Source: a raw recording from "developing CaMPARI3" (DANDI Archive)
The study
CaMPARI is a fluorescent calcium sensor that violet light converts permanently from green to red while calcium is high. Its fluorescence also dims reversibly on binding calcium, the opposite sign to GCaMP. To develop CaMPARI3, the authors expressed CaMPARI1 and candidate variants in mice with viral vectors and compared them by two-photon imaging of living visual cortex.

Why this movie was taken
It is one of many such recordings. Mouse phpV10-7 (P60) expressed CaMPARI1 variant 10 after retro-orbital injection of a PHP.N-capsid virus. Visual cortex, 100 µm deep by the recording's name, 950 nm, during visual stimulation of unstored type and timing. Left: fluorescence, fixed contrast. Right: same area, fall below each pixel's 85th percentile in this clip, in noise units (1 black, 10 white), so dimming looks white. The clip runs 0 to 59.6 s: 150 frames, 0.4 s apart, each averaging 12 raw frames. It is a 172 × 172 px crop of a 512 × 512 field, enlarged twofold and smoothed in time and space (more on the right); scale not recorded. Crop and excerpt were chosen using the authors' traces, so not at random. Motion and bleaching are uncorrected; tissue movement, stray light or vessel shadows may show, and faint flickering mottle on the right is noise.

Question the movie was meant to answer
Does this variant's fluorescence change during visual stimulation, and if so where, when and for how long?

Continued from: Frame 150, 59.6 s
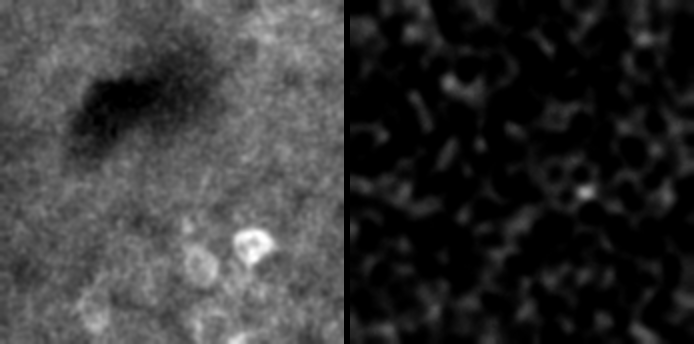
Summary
Neurons in superficial visual cortex express a sensor that should dim when spikes or synaptic input let calcium in, and brighten again as pumps and exchangers clear it. The clearest single-cell event is in the wedge-shaped neuron. It dims from 18.0 s, stays 7 to 8% down until about 21 s and recovers by 25 s, while the neuropil falls under 3% and the ring-shaped neuron by 1 to 2%. A compact site beyond the vessel gap, a rounded sensor-poor patch that may be a weakly labelled soma, dims repeatedly: about 7% near 1 s, 6% at 23 s, 10% at 29.6 s and 8 to 9% at 36–37 s relative to its surroundings, each time recovering within seconds. The whole field dims by about 4% near 38 s and 5% near 54 s. In the second of these the wedge-shaped neuron dims by 10%, peaking at 54.4–54.8 s, and recovers ahead of the neuropil by about 57 s. The ring-shaped neuron only follows the field. The tissue does not move sideways measurably and the labelled cells keep their outlines, so small depth shifts are possible but not shown.

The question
The movie answers this partly. Fluorescence changes, in the direction expected for calcium, and reverses: in the wedge-shaped neuron at about 18–23 s and 54–56 s, and beyond the vessel gap near 1, 23, 29.6 and 36.5 s for about 1 to 4 s each. At 18–21 s one neuron dims and its neighbour barely does, which argues against a general loss of light. At 54 s about half of the wedge cell's fall is shared equally by the ring-shaped neuron, neuropil and vessel gap, so only the remaining 5% is cell-specific. The field-wide dips are weak evidence for calcium. Bleaching is small, since the neuropil regains its full brightness at 41 s and ends only 2% down. Without stimulus times, no event can be called visually driven.

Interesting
1. The wedge-shaped neuron dims across its whole soma, rim included, and keeps its outline. Calcium in the cytoplasm explains this better than a slice through more nucleus. I favour calcium at 18–21 s with moderate confidence, and less at 54 s. Repeating the recording with a calcium-insensitive reference in the same cells would test it.

2. The field-wide dips lower neuropil, a soma and the vessel gap by similar fractions, and are somewhat stronger around and beyond the gap. A vessel-driven loss of light is a good candidate, since GFP alone changes with vessel area in mouse visual cortex (PMC12119086); shared synaptic input is the alternative. Confidence is moderate that they are largely optical. A plasma dye and the reference fluorophore, with locomotion recorded, would separate them.

3. The site beyond the gap dims at least four times on a dark patch that is always present. It may be a weakly labelled, recurrently active neuron, or a nucleus moving slightly in depth. Confidence is low. A nuclear marker with volumetric imaging would tell, and the stimulus log would show whether its dips share a phase; drifting gratings shown for 4 s have driven dimming of CaMPARI1 in visual cortex (PMC9871923).

